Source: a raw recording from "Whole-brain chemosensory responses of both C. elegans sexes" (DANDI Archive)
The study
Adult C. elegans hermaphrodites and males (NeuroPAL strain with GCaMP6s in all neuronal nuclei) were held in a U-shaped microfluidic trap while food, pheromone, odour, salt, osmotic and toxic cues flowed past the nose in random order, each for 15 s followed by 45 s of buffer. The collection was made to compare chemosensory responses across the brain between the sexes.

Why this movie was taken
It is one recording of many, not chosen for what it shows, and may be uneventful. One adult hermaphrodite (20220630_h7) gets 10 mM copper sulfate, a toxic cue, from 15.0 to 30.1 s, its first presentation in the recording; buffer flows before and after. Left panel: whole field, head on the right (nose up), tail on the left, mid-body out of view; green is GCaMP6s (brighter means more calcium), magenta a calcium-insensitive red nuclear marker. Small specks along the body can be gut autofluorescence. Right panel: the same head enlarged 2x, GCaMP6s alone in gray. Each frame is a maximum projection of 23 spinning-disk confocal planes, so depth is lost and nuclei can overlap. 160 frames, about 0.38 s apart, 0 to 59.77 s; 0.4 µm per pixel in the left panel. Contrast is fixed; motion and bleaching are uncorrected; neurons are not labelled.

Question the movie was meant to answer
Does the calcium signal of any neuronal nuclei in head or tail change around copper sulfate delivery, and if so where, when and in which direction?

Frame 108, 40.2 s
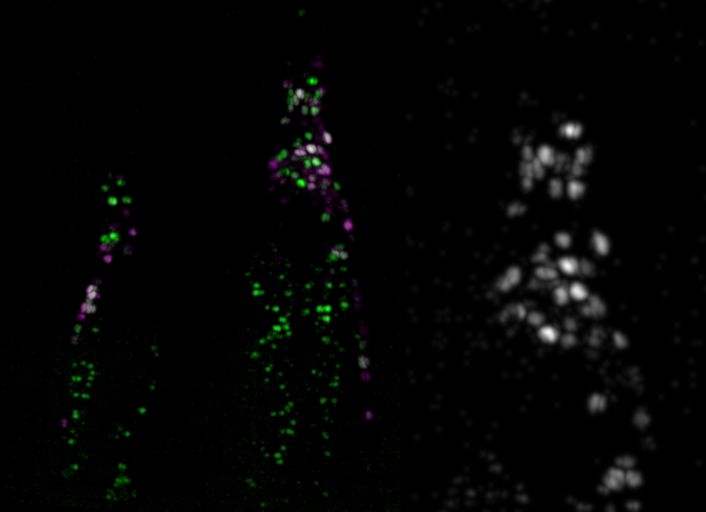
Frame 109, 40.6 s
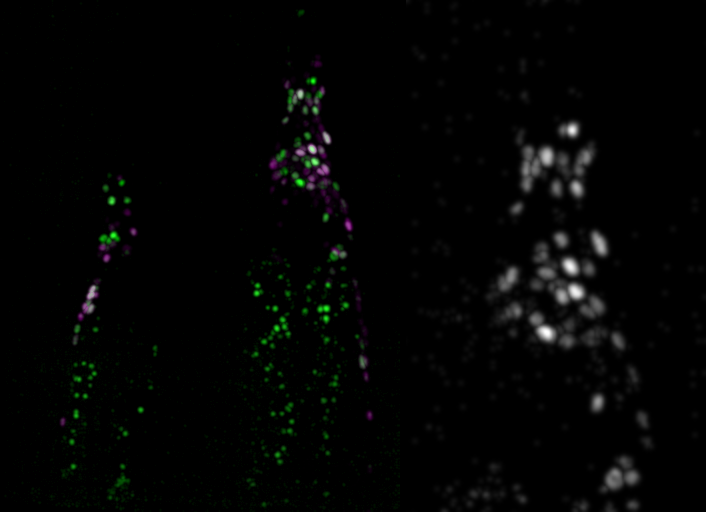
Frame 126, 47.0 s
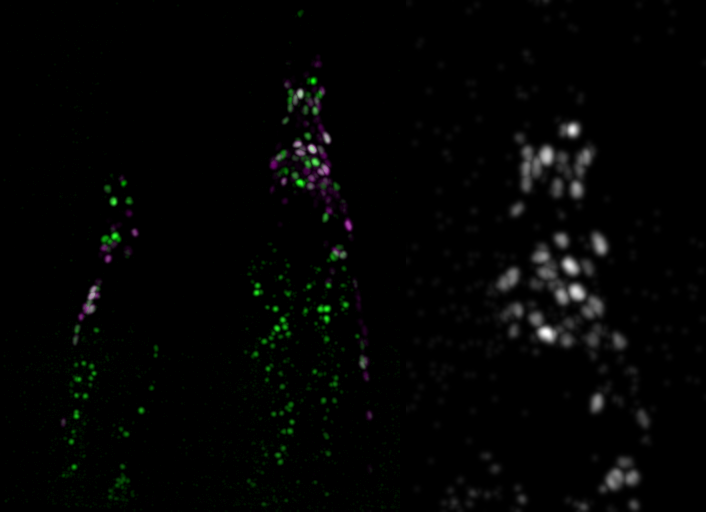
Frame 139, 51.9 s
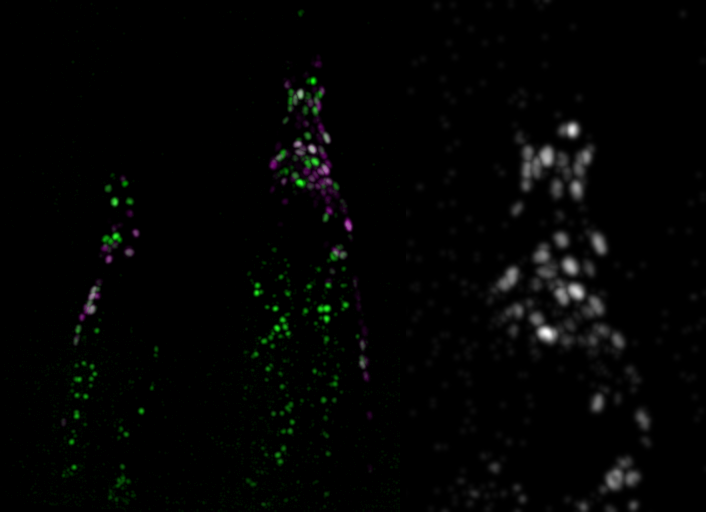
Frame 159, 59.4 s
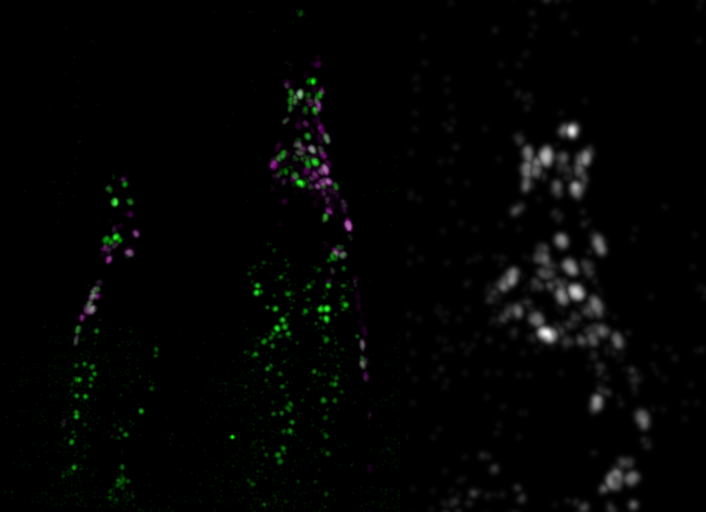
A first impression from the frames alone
The OFF response does not decay: it stays high for over 20 s, through a jolt and a brain-state change. Notes: after reaching its raised level near 36 s the nucleus holds it past the movement at 40.2 s and through the switch at 43 to 53 s, and is still well above its pre-copper level at the end. Inference: a simple rebound should relax once the cue is gone. A plateau this long suggests bistable membrane properties, sustained synaptic drive or a slow reset of adaptation, and could act as a short memory of the toxic cue. Its independence from the alternating groups points away from the motor-command network.

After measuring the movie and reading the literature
A neuron stays raised after copper is gone
In one worm, one head nucleus brightens about two seconds after toxic copper is switched off and stays bright for at least 25 seconds through a small movement and a change of brain state, but with a single trial we cannot tell a copper "off" response from a chance switch, and nothing shows that it is a memory of copper.

One nucleus of 64, in one worm and one copper trial, brightens soon after copper leaves the water and stays bright until the film ends. That part of the first reader's account holds. Whether copper caused it is not settled: no second copper movie exists, and the test I could run came out against cue-locking. Time-shifted traces meet the fall-rise-hold measure 2.8 times per shift on average, against one real case, and steep rises do not cluster at copper removal: 1 of 41 changing nuclei, with 2 and 3 in neighbouring windows.

The plateau itself is secure. A fit separating the nucleus from its two neighbours gives 1.2 before copper, 1.85 at 35-40 s and 2.10 at 52-60 s. It passes through the small jolt at 40.2 s and, during the plateau, follows neither alternating group (r = 0.03 and -0.14), although over the whole clip the correlations are -0.44 and 0.34.

The two channels disagree about copper itself. Magenta falls from 13.0 to 7.5 beginning 1.2 s after copper arrives, then rises from 32.0 s to hold 20.5-21.3. The GCaMP-labelled channel shows the rise but no fall (p = 0.65 and 0.80). Magenta is labelled calcium-insensitive, yet in strongly changing nuclei of all six movies it moves with green and by more. I infer swapped or mixed channels; the raw labels were not available. Until that is checked, suppression by copper is not established.

Depth is lost in the projection. Fall and rise centroids lie about 0.5 µm apart, so two stacked nuclei remain possible. The early high level lies about 0.9 µm from the rise, so I no longer read it as the tail of an earlier plateau.

In a male given isoamyl alcohol, 1 of 89 nuclei also steps up on removal (10.1, then 22.5, then 22.2). It differs: it rises first at cue onset, and its green signal loses about half the rise by the end. No nucleus met the measure in buffer, sorbitol or either NaCl movie.

OFF cells are known. The nearest source I opened reports an OFF response to copper in ASI, and AWC calcium after odour returns at about 40 s. What is left as new is only a flat level held for at least 25 s in an unidentified cell. An ordinary slow OFF response is my best reading at 0.5, a coincident spontaneous switch 0.2, bistability or memory 0.1. Repeated copper trials in the full recording, with NeuroPAL identity, would decide. The source paper could not be found.

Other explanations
1. Spontaneous switch coinciding with copper removal (about 0.2, raised after the sham test). For: steps are common (12 of 64 nuclei rise over 1.5x between 42-47 and 55-60 s) and rises do not cluster at cue-off. Against: two magenta edges in this nucleus match both cue edges; it tracks neither group in the plateau.
2. True bistability or short memory of copper (about 0.1). For: flat magenta top, survives the state change. Against: nothing copper-specific shown, single trial, end not filmed.
3. Sustained change of upstream drive (about 0.1). Not separable from the best explanation here.
4. Projection, stacking, motion or neighbour overlap (about 0.1). Maximum projection could let a second nucleus at another depth supply the rise, and a 0.2-0.4 µm head shift occurs at 31-33 s with the flow switch. Against: the fit separates both side neighbours, the rise is 2.8-fold, and the 16 s fall has no matching shift. Averaging did not create it: it is visible in single frames.

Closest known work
Nearest: PMC8045692 (review; opened at the copper passages). Same: CuSO4 elicits an OFF response in ASI, within reciprocal inhibition with ASH (citing Guo et al. 2015); copper lowers PHA/PHB calcium and removal raises it; ASH has an OFF response to 10 mM copper. Left as new: only a flat level held at least 25 s in one unidentified head nucleus; no such plateau appears in the passages read.

Others opened:
- PMC3426523 (model): AWC falls in odour, rises on removal, peaks within 10 s, returns at about 40 s. Odour, not copper.
- PMC6034901: AIB inhibited during and raised after a noxious cue; ASH OFF peaks of 4-6 s. Sorbitol at 1-2 M.
- PMC6894930: AIA is bistable, plateau potentials in other neurons, AWC inhibited by isoamyl alcohol. No copper.
- PMC5931959: ASH suppresses ASI. NaCl and nutrients.
- PMC12324235: AWC-OFF inhibited on addition and activated on removal of odour in mutants.
Seen in search only, not opened: PMC5307315, phasmid responses.

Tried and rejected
- Sham time shifts and rise-timing counts: came out against population cue-locking. They do not test the match of two edges in one cell.
- Fixed-pixel difference maps without registration: dominated by drift after 31 s.
- Nucleus at right-panel (181,267) as target: back to baseline by 50 s, not the cell described.
- Cells at (196,331) and (235,417): follow brain state.
- Copper-suppressed population: 6 of 64 magenta nuclei fall over 25%; the other 5 were already declining from 0-5 s to 10-15 s, so they are not evidence for copper inhibition.
- Magenta as a motion control: rejected. In nuclei whose magenta changes over 2-fold (6-26 per movie, six movies), green changes are correlated but smaller (median r 0.92-0.96, log-log slope 0.40-0.70). Over all nuclei magenta has the larger range in only 48-64% per movie, and in sorbitol the typical magenta range is smaller. Swapped or mixed channels is therefore an inference.
- A check returned nothing and a check failed; replaced by checks.

